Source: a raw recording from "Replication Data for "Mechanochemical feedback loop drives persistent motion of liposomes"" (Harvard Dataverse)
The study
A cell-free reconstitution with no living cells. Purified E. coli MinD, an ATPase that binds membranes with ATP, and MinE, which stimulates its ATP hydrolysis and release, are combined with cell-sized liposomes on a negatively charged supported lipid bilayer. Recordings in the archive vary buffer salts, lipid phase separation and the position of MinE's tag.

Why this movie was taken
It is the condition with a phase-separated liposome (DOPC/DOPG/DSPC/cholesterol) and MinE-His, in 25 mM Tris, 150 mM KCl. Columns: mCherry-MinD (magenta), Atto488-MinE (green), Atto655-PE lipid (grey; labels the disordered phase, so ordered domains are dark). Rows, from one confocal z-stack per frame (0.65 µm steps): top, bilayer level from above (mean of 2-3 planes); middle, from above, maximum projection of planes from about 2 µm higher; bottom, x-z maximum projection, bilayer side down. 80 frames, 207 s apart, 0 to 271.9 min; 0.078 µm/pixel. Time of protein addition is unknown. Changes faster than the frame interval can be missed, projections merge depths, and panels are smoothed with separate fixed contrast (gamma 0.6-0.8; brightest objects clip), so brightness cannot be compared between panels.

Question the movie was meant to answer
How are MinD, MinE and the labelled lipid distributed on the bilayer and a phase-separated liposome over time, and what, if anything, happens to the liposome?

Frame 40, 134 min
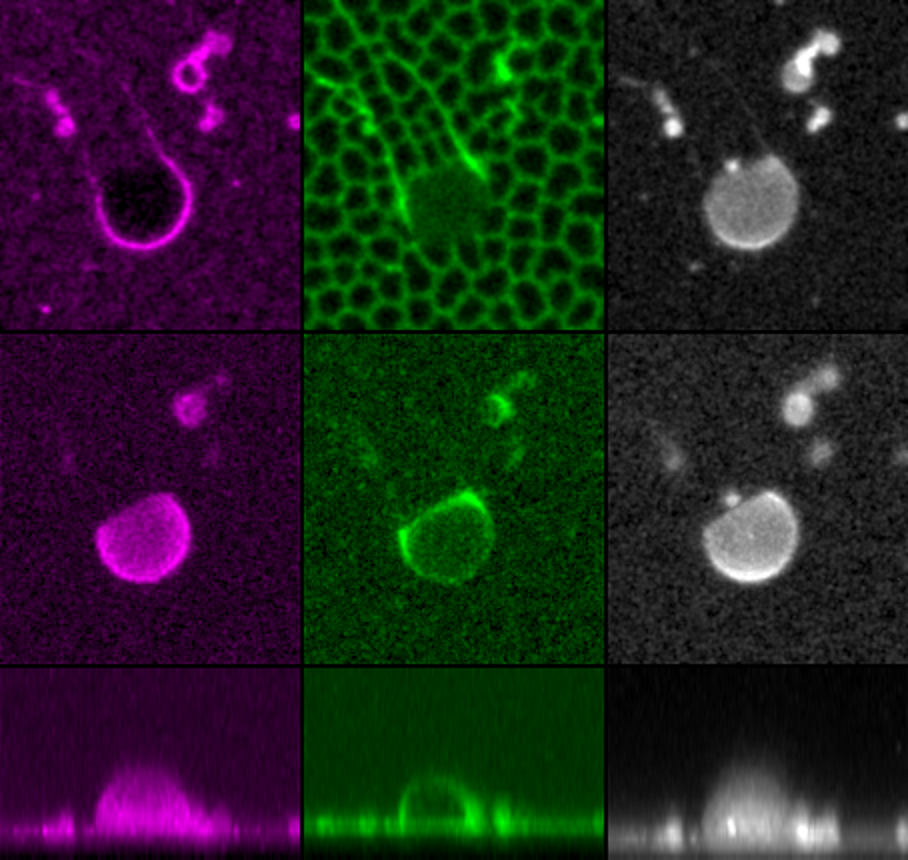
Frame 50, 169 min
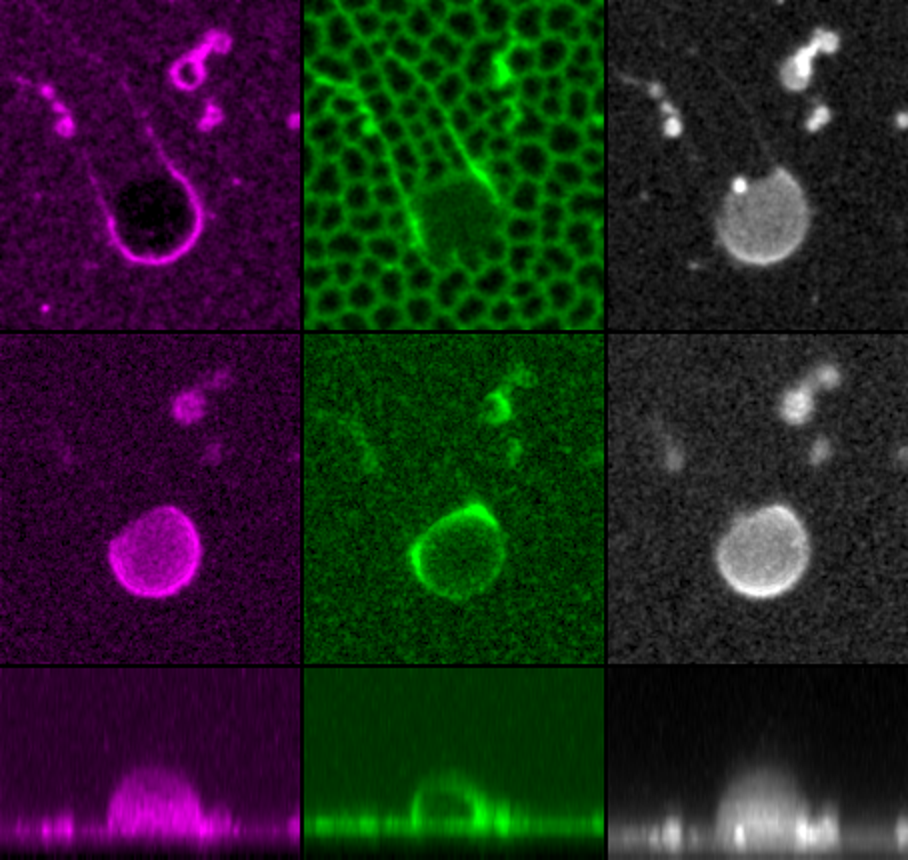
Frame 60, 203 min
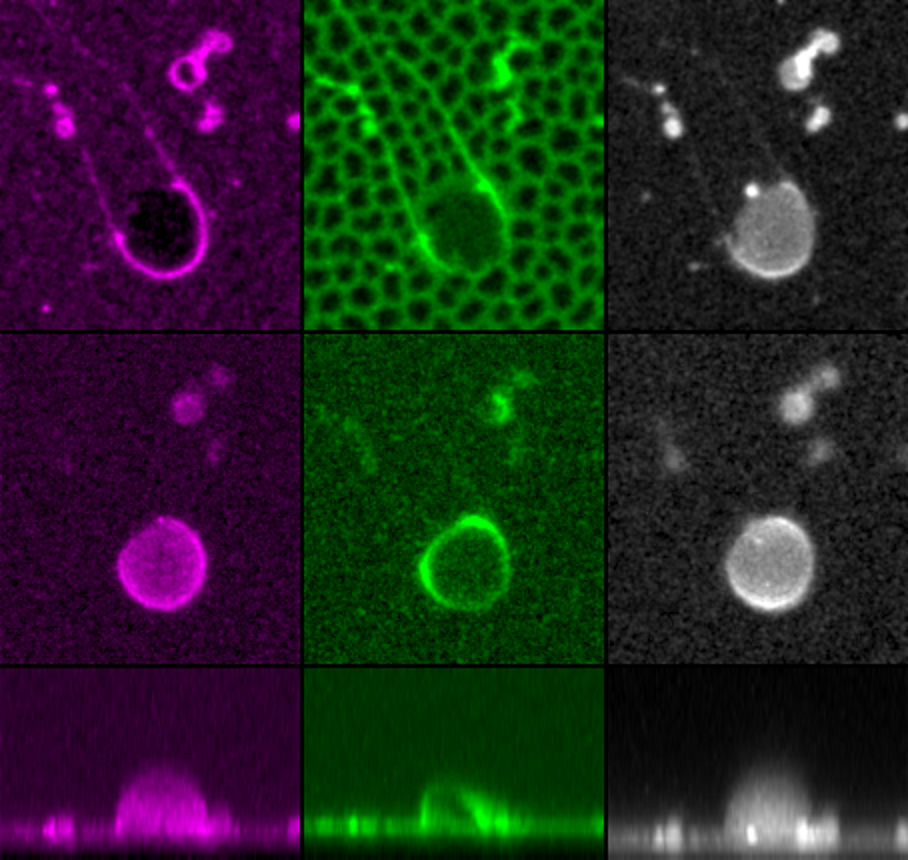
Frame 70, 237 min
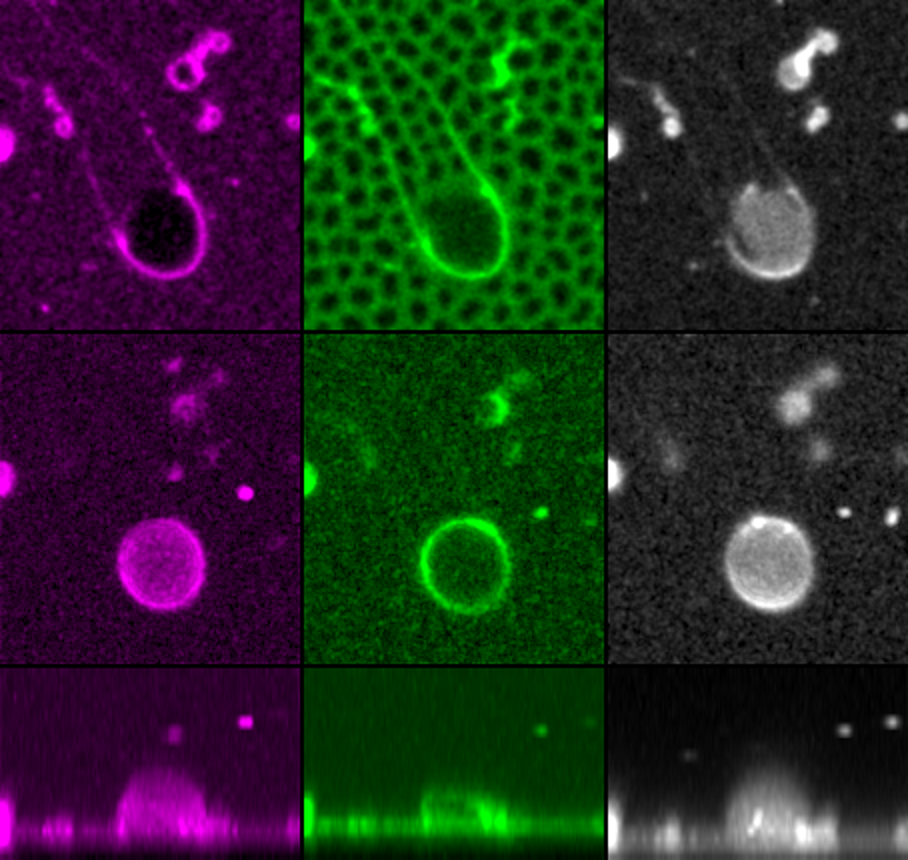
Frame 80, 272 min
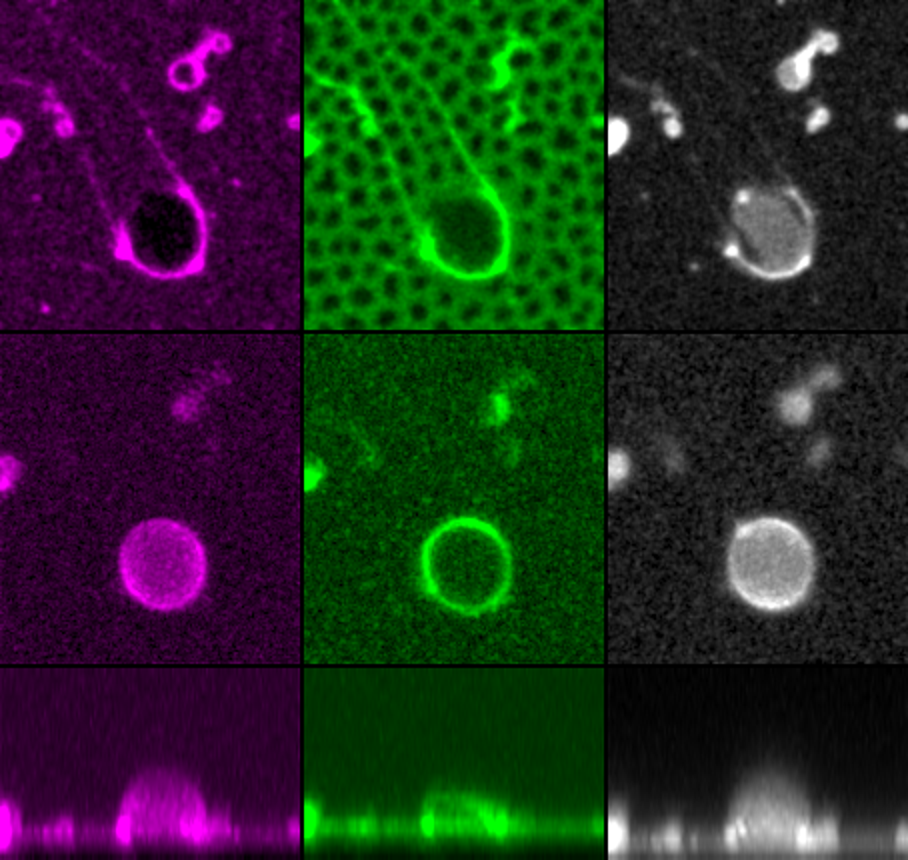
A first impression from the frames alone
MinE advances along both flanks of the contact rim and closes at the front about when crawling stops. Seen: at bilayer level MinE is first strong only at the rear corners. It then lights one flank by about 162 min and both by about 176 min, reaches further forward at 193-207 min, and encloses the rim by about 217-224 min. The leading edge makes its last advance by about 214 min. Inference: the MinE-rich state may spread along the rim as two arms that remove the front-to-rear difference, giving a progressive brake. Slowing started before the arms were evident, so this may be only part of the cause, or an effect of the general MinE rise.

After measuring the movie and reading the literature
MinE rings a crawling liposome as it stops
In one protein-driven liposome, the protein MinE, first concentrated at the rear corners, lit up along both sides of the contact edge while the liposome crawled, and most of its brightening at the front came as or after the front stopped moving.

This rests on one liposome; none of four other movies clearly repeats it, and no perturbation was available, so cause is untested.

A phase-separated liposome crawls over a bilayer carrying MinD and MinE, with its dark ordered cap at the rear, MinD round its leading edge and MinE at the two rear corners. The first reader saw MinE then run forward along both flanks and close at the front about when crawling stops. That observation holds. In an angle-time map of the contact rim two MinE arms converge on the front: half-rise comes at 169 and 190 min on the sides, about 200 min on the flanks and 217 min at the front. The front goes from about bare-bilayer level to 2.7 times it, so this is more than general brightening.

The proposed meaning, a progressive brake, is weaker. The leading edge slowed from 4.5 to about 2.6 um/h before the arms moved far, held about 2 um/h while they advanced, and stopped at about 211 min. Front MinE rose modestly before 190 min, stayed flat to 210, then climbed for some 40 min after the stop.

A slow build-up of MinE wherever the edge hardly moves would give two arms, because the flanks of a slowing circle settle before its front. Half-rise followed local settling at 11 of 11 directions, and a model driven by measured edge speed fitted best of four (R2 0.93, against 0.90 for steadily advancing arms). The same test also counts against it: the first quarter of the rise preceded settling at 5 of 11 directions, the fits differ little, and settling order is partly geometry. A critical-speed version failed. I put this reading at 45%.

A second reading is nearly as good. MinE also rises on the liposome wall about 2 um up at similar times, and the dark rear cap fades from the upper view from about 160 min, before the stop. Dark crescents later appear inside the rim at bilayer level. The liposome is reorganising its domains or shape, and losing the rear cap could itself end the asymmetry behind the motion. Averaging of planes near the bilayer means a shape change could also alter rim brightness.

The nearest paper opened, PMC7986748, describes MinDE-driven rim deformation and spreading of flat vesicles. What remains new against the passages read is MinE filling a crawling liposome's rim from rear to front around arrest. The source paper, which reports persistent motion by its title, could not be read and may already describe it. Adding MinE to moving liposomes, or stopping them by another means, would separate cause from consequence.

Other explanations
1. Progressive brake by spreading arms (first reader), about 20%. For: flank MinE rises from about 170 min and the early front rise precedes the stop at 211. Against: speed had already fallen from 4.5 to about 2.6 um/h before the arms advanced; smoothed speed was about 1.9-2.05 um/h from 179 to 200 min while mean tip angle fell from 74 to 54 deg; most front MinE came after the stop. A brake acting from the flanks is not excluded. Needed test, not available: MinE added to moving liposomes, or motion stopped by another means.

2. Loss of the rear ordered cap, or a whole-liposome state change that moves MinE and ends the asymmetry, about 30%. For: the dark rear notch closes in the upper view; rear upper lipid rises from 0.25 at 159 min to 0.46 at 179 and 0.67 at 210, and rear MinD from 0.14 at 148 to 0.43 at 200, so this starts before the stop. The side-view MinE band tilts. Dark crescents lie inside the rim late. Against: it does not by itself explain the front MinE step at the stop. The 3-D shape cannot be recovered from these projections.

3. General MinE rise, clipping or mesh walls, about 5% as the whole explanation. Front/background ratio grows from about 1 to 2.7 and a uniform rise fits worst. It probably contributes to the early front rise.

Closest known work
- PMC7986748 (opened at passages; Angew Chem 2021). Nearest paper opened. Same: MinDE with membranes adhering to a supported bilayer; protein cycles deform the rim and drive spreading, depending on salt. Differs: oscillations on flat vesicle stacks, not persistent crawling of a phase-separated liposome. Left as new relative to the passages read: MinE filling a contact rim from rear to front around the time motion ends.
- PMC6823393 (search result only). Min proteins made inside liposomes deform them; crawling is not mentioned in the opening shown.
- PMC12080341 (search result only). Vesicles migrate up ligand-density gradients, without Min proteins.
- Nature Physics 2023 source paper (no PMC id, not readable). Presumably the closest; it may already report this.

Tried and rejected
- Uniform MinE rise: worst of the fits and contradicted by the angular map and bare-bilayer template.
- Stage drift: under about 2-3 px against about 143 px of travel.
- Projection, averaging, excerpting: the top row averages 2-3 planes, so a change in liposome shape near the bilayer could alter rim brightness and width; this could shape the flank signal and is not excluded. It is unlikely to make the whole effect, since the angular order also appears in the separate upper projection. Smoothing and the 207 s interval limit timing to about 3-7 min. Fixed contrast clips late MinE, so end values and half-rise times are biased early. This is a crop of one liposome chosen by the authors, so frequency is unknown.
- Single critical edge speed: failed.
- Relative tip thresholds failed late for the right arm; fixed ones were used.
- First scripts for other-movie tracking and the fixed-direction test gave no output and were rewritten. Tracks in 3739-6 and 3739-2 are rough.

